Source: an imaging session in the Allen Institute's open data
# One interneuron type, two timetables: in one mouse, VIP cells in area AM mark the new picture while those in V1, LM and AL fill the gaps

When a mouse watches a familiar picture flash over and over, the VIP interneurons of its visual cortex usually do something backwards. They fall quiet when the picture appears, climb during the blank that follows, and climb highest when a picture fails to come. In this mouse, VIP cells did exactly that in primary visual cortex (V1) and in the lateromedial and anterolateral areas (LM and AL).

In the anteromedial area (AM), recorded at the same time, they did nearly the opposite. They barely registered missing pictures, and they burst when the picture changed, starting before the mouse licked to report it. All four populations rose and fell together with arousal over seconds, yet within each second AM kept its own timetable. This is one site per area in one animal, so it shows that such a split can exist, and cannot say how common it is.

## The circuit and the experiment

VIP cells, named for the vasoactive intestinal peptide they make, are inhibitory neurons concentrated in the upper cortical layers. Other work has shown that they chiefly inhibit somatostatin interneurons, which inhibit them in return and also inhibit pyramidal cells. An active VIP population can therefore loosen the inhibition on its patch of cortex, and its timing suggests when that patch is most open to input. AM lies on the medial side of the visual cortex and overlaps the region often called posterior parietal cortex.

The mouse, a female of six and a half months, was head-fixed on a running wheel in the Allen Institute's change-detection task. One of eight natural pictures flashed for 0.25 s every 0.75 s, and a lick just after the picture changed earned water. On 187 occasions a flash was left out. She had been trained on another set of pictures, and this was her third session with the present one. Five minutes of grey screen came before and after the hour-long task, and a film closed the session.

For 45 minutes she worked eagerly, catching 92 of 103 changes, though she also licked at about one in five repeated flashes. In the last 15 minutes she largely gave up and caught 12 of 87.

The calcium indicator GCaMP6f reported activity about 11 times a second at two depths per area, between 133 and 275 µm. After 13 probable duplicates between depths were set aside, 106 cells remained: 30 in V1, 24 in LM, 26 in AL and 26 in AM. Activity is given as percent fluorescence above a cell's quiet level (% ΔF/F), and differences as points on that scale, with standard errors across trials. Cells counted as responding passed a shuffle test corrected for the number of cells.

## 1. The omission ramp stops short of AM

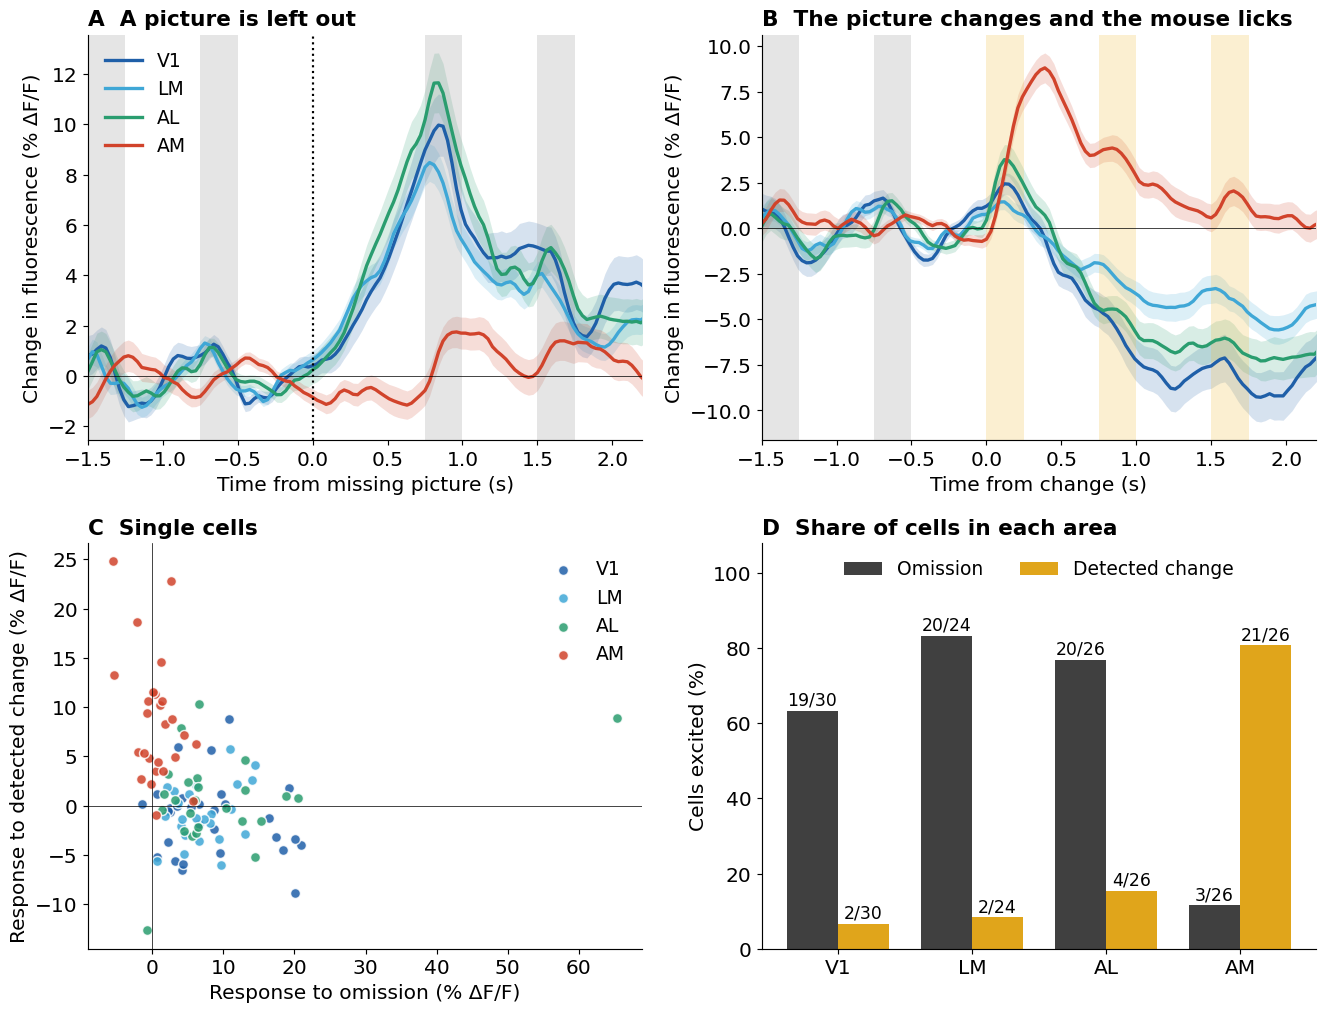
Panels A and B show the mean of each area, with shaded bars marking the flashes. In V1, LM and AL, an omission excited 59 of 80 cells, and the population gained 8.5 ± 0.8 points by the time the next picture arrived. The three areas were much alike, at 8.3, 7.1 and 10.0 points. In AM only 3 of 26 cells were excited, and the mean gain was 0.6 ± 0.5. AM cells answered the returning picture instead, with about 2.4 points.

A change that the mouse detected reversed the pattern. It excited 21 of 26 AM cells, which gained 8.6 ± 0.8 points about a third of a second after onset. At that moment only 8 of the other 80 cells were excited, and their mean had fallen by 0.5. Ordinary repeats split the areas in the same direction: they suppressed 51 of the 80 cells and excited 3, while in AM they excited 9 and suppressed 2.

The division is sharp enough to place most single cells (panel C). On held-out trials, these two responses alone correctly sorted 24 of 26 AM cells and 73 of the 80 others. Both depths in AM agreed, and the responses were about five times larger in cell bodies than in the surrounding tissue. AL did show a trace of the AM pattern, a 3-point blip about 0.1 s after a change, but it was quickly cut off.

The ramp itself is well known. Garrett and colleagues (eLife, 2020) found that novel pictures drive VIP cells, whereas familiar pictures suppress them and omissions release them. Najafi, Russo and Lecoq (iScience, 2025) found no significant difference between V1 and LM. By the third session, then, three areas here already treated these pictures as familiar, while AM responded in the manner described for novel ones. A plausible mechanism is that each picture recruits somatostatin cells that silence VIP cells in V1, LM and AL, and that in AM excitation wins instead. Somatostatin cells were not recorded.

## 2. The AM burst is timed by the picture and is largest when the mouse responds

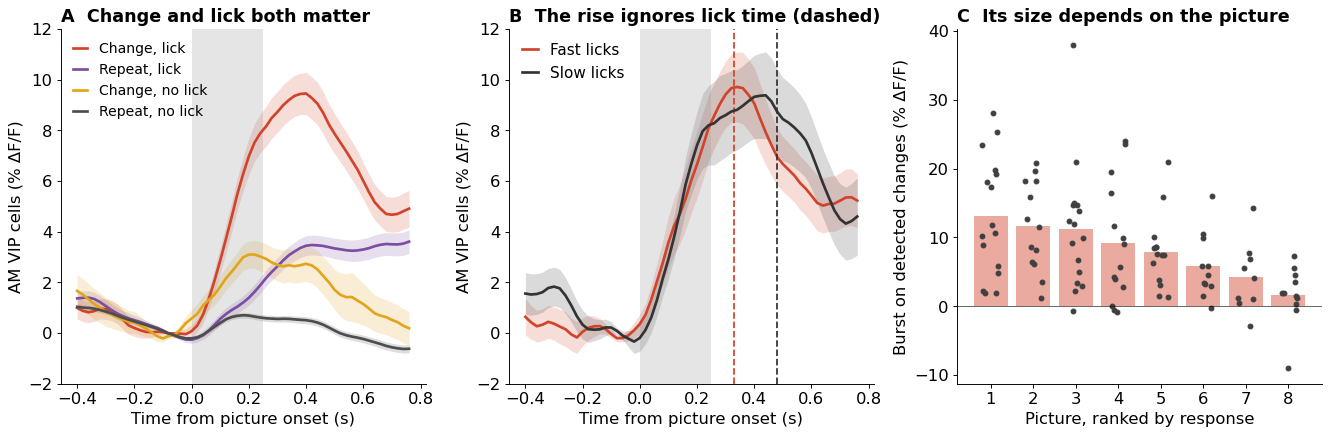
AM cells gained 8.6 points for a change with a lick, 2.3 for a missed change, 2.9 for a mistaken lick at a repeat, and 0.5 for a repeat without a lick. Neither the change nor the lick was enough for the full burst, and the two together gave more than their sum.

The burst began about 0.1 s after the picture appeared and was half grown by 0.15 s. A running mouse began to brake at about 0.2 s. The median lick, and with it the water, came at 0.37 s, near the burst's peak, so reward cannot have started it. Nor did its rise move with the lick. It reached half height at 0.15 s in the fastest third of trials, with licks at 0.33 s, and at 0.14 s in the slowest third, with licks at 0.48 s.

Most misses came after the mouse had lost interest, which makes hits and misses hard to compare. Still, within those last 15 minutes her 12 hits drew a median of 6.3 points, against 2.1 for misses. Over the whole task, hits exceeded misses by 6.4 ± 1.4 points after allowing for speed, pupil size, picture and time in the session. The brain shifted slightly around each lick, but the shift lagged the burst, and the burst was no larger on the trials with most movement (7.5 points, against 9.2 with least).

The burst is not simply a command to lick. On detected changes it ranged from 13.1 points for the best picture to 1.6 for the worst (p = 0.001; about 11 and 2.5 on held-out trials), yet median reaction times to all eight lay between 0.35 and 0.38 s. The mouse could respond promptly with almost no burst in these cells. It may still bear on detection. The same two pictures were weakest in both halves of the task, and while eager she missed 7 of 26 changes to them, against 4 of 77 to the other six.

Those two pictures also made AM behave a little like the other areas. When one of them was omitted, AM cells rose by 2.7 ± 1.0 points, against a fall of 0.5 for the other six (p = 0.005). AM's timetable therefore depends partly on what it is shown.

The likeliest reading is a visual response, strongest for a fresh picture, that is amplified when the animal is ready to act. Pho and colleagues (Nature Communications, 2018) found that most responsive parietal neurons, at a site overlapping AM, respond only during task engagement, though theirs reflected the choice more than the stimulus. Whether the amplification comes from frontal feedback or from a neuromodulator is open.

## 3. During drinking, V1, LM and AL fall further than stopping explains

From 1 to 2.5 s after a rewarded change, 61 of the 80 cells in V1, LM and AL were below their earlier level, and the population had dropped 6.2 points. The drop was 10.3 points when the mouse had been moving and only 1.2 when she was already still and the cells had little activity to lose. Stopping to drink accounts for about half of it, since equally sharp slowdowns without a reward lowered the cells by about 5 points. The rest could come from the new picture, the licking or the water, which all arrived together.

AM cells did not share the fall. At 134 µm they were back near their earlier level, and at 225 µm, 8 of 13 stayed brighter, with a mean gain of 3.4 ± 0.7 points. This is weak evidence for a layered circuit, because the deeper plane sat 2 to 4 points above the shallower one in every area. The tissue between cells brightened in step with licking in all four deeper planes, so part of the difference may be optical.

Szadai and colleagues (eLife, 2022) reported that reward activates most VIP cells across the cortex during early learning of an auditory task, with fast responses over-represented in parietal cortex. No such general activation appeared here. One guess is that it fades once rewards become routine.

## 4. Under one picture, VIP activity builds with repetition

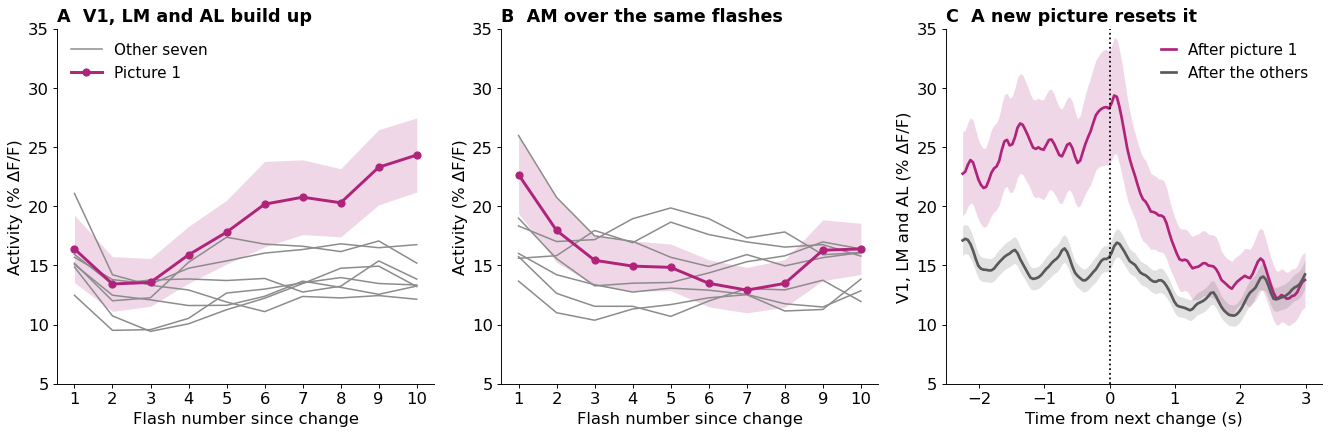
Repetition usually weakens sensory responses. But while one particular picture was repeating, the cells of V1, LM and AL grew steadily more active. This was picture 1, which also drew the largest burst in AM. They started at the same level as for any other picture, then rose from 13% at the second flash to 24% at the tenth, six seconds later. Under the other seven pictures they went from 12% to 14%. When picture 1 was replaced, activity fell from 26% to 16% in about a second.

Across its 25 runs of flashes, picture 1 held these cells at 23% on average, against 14% for the rest, at nearly identical mean running speeds (4.9 and 4.7 cm/s). It ranked first in each half of the task, and a smaller excess remained when the mouse had been still for two seconds (8% against 5%). With speed and pupil allowed for, chance selection of the best of eight does not explain it (p < 0.001).

The growth is less secure than the raised level. The mouse picked up more speed during these runs, and allowing for speed and pupil reduced the extra rise from 8.2 points to 5.5 ± 2.4. It was also weaker in the second half of the task. AM showed no growth over the same ten flashes, although it rose later in the runs that lasted longer.

Millman and colleagues (eLife, 2020) showed that VIP cells in V1 favour low contrast and are suppressed by high contrast, with somatostatin cells tuned the opposite way. Picture 1 may recruit little inhibition at these sites, so that each gap's ramp starts from where the last one ended. Slow calcium clearance could add to the accumulation. The pictures themselves were not available, so this remains a guess.

## 5. Most cells keep their preferences through the hour

VIP cells are often described as weakly tuned, and here their preferences were modest but widespread. Once running and pupil were allowed for, the sustained level of 83 of the 106 cells depended on which picture was repeating. In the typical cell, the picture explained about 12% of the remaining variation between runs of flashes. Picture 1 was the favourite of 35 of the 80 cells in V1, LM and AL, but of only 3 in AM.

A cell's profile across the eight pictures in the first half hour matched its profile in the second with a median correlation of 0.68, where shuffled pictures gave at most about 0.2. Randomly interleaved halves gave 0.65, so there was no detectable drift, even though the mouse went from eager to indifferent. Without picture 1 the correlation was still 0.59. The single best picture was less dependable, staying the same in 52 cells.

The cells also kept their roles. Their ranking by omission response correlated at 0.73 between halves, and their ranking by change response at 0.80. Such steadiness suggests stable inputs whose overall strength is turned up and down by the animal's state.

## 6. When the pictures stop, activity goes far beyond the omission ramp

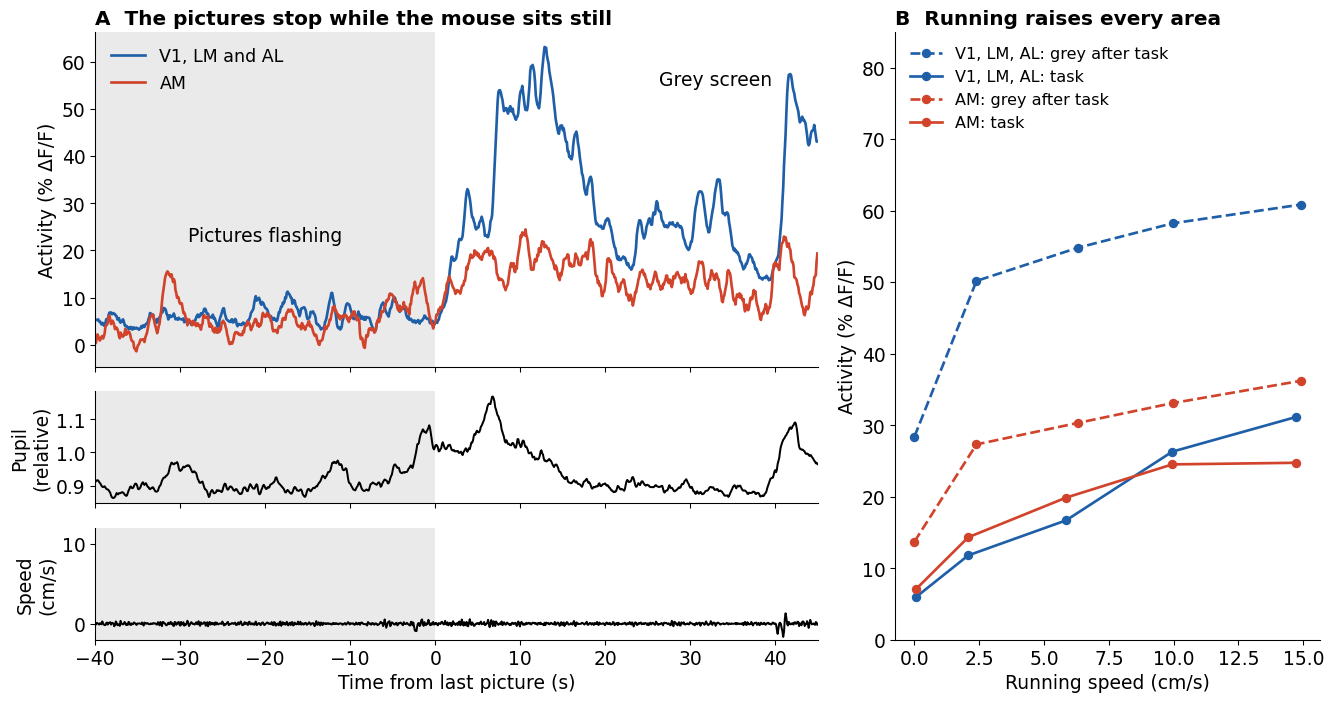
The end of the task supplied a natural experiment. The mouse had been still for over three minutes, and she did not run for another 46 s. Cells in V1, LM and AL rose from 6% to an average of 43% between 5 and 20 s after the last picture, peaking near 13 s. That is about nine times the gain from a single omission in a still mouse. AM rose too, but only from 5% to 18%. Even among the 80 ramping-area cells, those with larger omission responses tended to rise more (rank correlation 0.37).

This happened once, and arousal probably contributed. The pupil was already widening before the last picture, and it widened further as the eye jumped at about 6 s, just before the steepest climb. Another jump, with a twitch of the wheel at 40 s, drove the cells almost as high again. But between 20 s and that twitch, the pupil was back to its earlier size and activity was still 23%. Through the whole grey period, these cells stayed well above their task level at every running speed (panel B).

The omission ramp may thus be the first second of a longer release from suppression. It was already under way before the missing picture was due, and in these three areas its size did not depend detectably on which picture was missing. Nitzan and Buzsáki (Science Advances, 2025) found that spiking in visual cortex ramps without interruption through an omission, and read it as an aftereffect of the last picture. Here the ramp did steepen after the due time, so some role for expectation remains possible.

Release alone does not explain the high level. In a still mouse, these cells averaged only 10% on the grey screen before the task, when her pupil was smaller, and 28% after it. Yet in the session's first minute, as she ran in front of the same grey, they reached 58%, about as high as when she ran after the task. They can therefore get there without a rebound from an hour of stimulation, and the animal's state probably matters.

When the film began, with the mouse again still, V1 cells rose from 24% to 42% and AM cells from 9% to 35%, while LM rose only slightly and AL fell. A minute into the film, all four areas were below 10%.

## 7. Arousal lifts all four areas and scales the fast responses

Running and pupil size were the strongest slow influences during the task. Activity rose with speed in 95 of 106 cells and with pupil diameter in 91. Between rest and running faster than 5 cm/s, V1, LM and AL went from about 5% to 25%, and AM from 6% to 23%. AM's missing ramp therefore cannot be blamed on unresponsive cells.

Running tripled the omission ramp, from 4.2 to 12.6 points, and nearly doubled the AM burst, from 6.0 to 10.9. It did not create a ramp in AM, which gained just 0.7 points. Losing interest in the task left the ramp intact, at 8.0 points before and 9.6 after. The ramp depends on how aroused the mouse is, and apparently not on whether she is working.

AM stood slightly apart here too. Allowing for time in the session, its activity followed pupil size more than speed, with standardised weights of 0.55 and 0.21, whereas V1 weighted the two about equally (0.37 and 0.44). With both influences removed, V1, LM and AL still fluctuated together, at correlations near 0.7, while each correlated with AM at only 0.4 to 0.5.

Saccades, the quick jumps of the eye, were rare, about four a minute, and almost always accompanied wheel movement. They were followed by a small dip of 1.7 points in the population, which cannot be separated from that movement. Only one of the 104 detected changes coincided with one, so they do not explain the burst. Acetylcholine, known from other work to excite VIP cells during locomotion, is the natural candidate for the shared slow signal.

## What this suggests about the system

In this mouse, how active VIP cells were followed arousal everywhere, while when they were active differed from site to site. If their output disinhibits pyramidal cells here as it does elsewhere, V1, LM and AL would be most open to input just before a picture arrives or when none comes. AM would be most open in the few hundred milliseconds around seeing a change and acting on it.

Three explanations of the split remain. AM may be wired differently. It may lose its response to novelty more slowly, in which case its VIP cells should acquire the ramp with more days of exposure. The two pictures that gave AM a weak burst and a small ramp would fit this if they were carried over from training, which this session's records do not establish. Or the AM site may have viewed a part of the visual field that the pictures drove differently, since receptive fields were not measured in this session. Following the same cells across days, with their receptive fields known, would tell these apart.

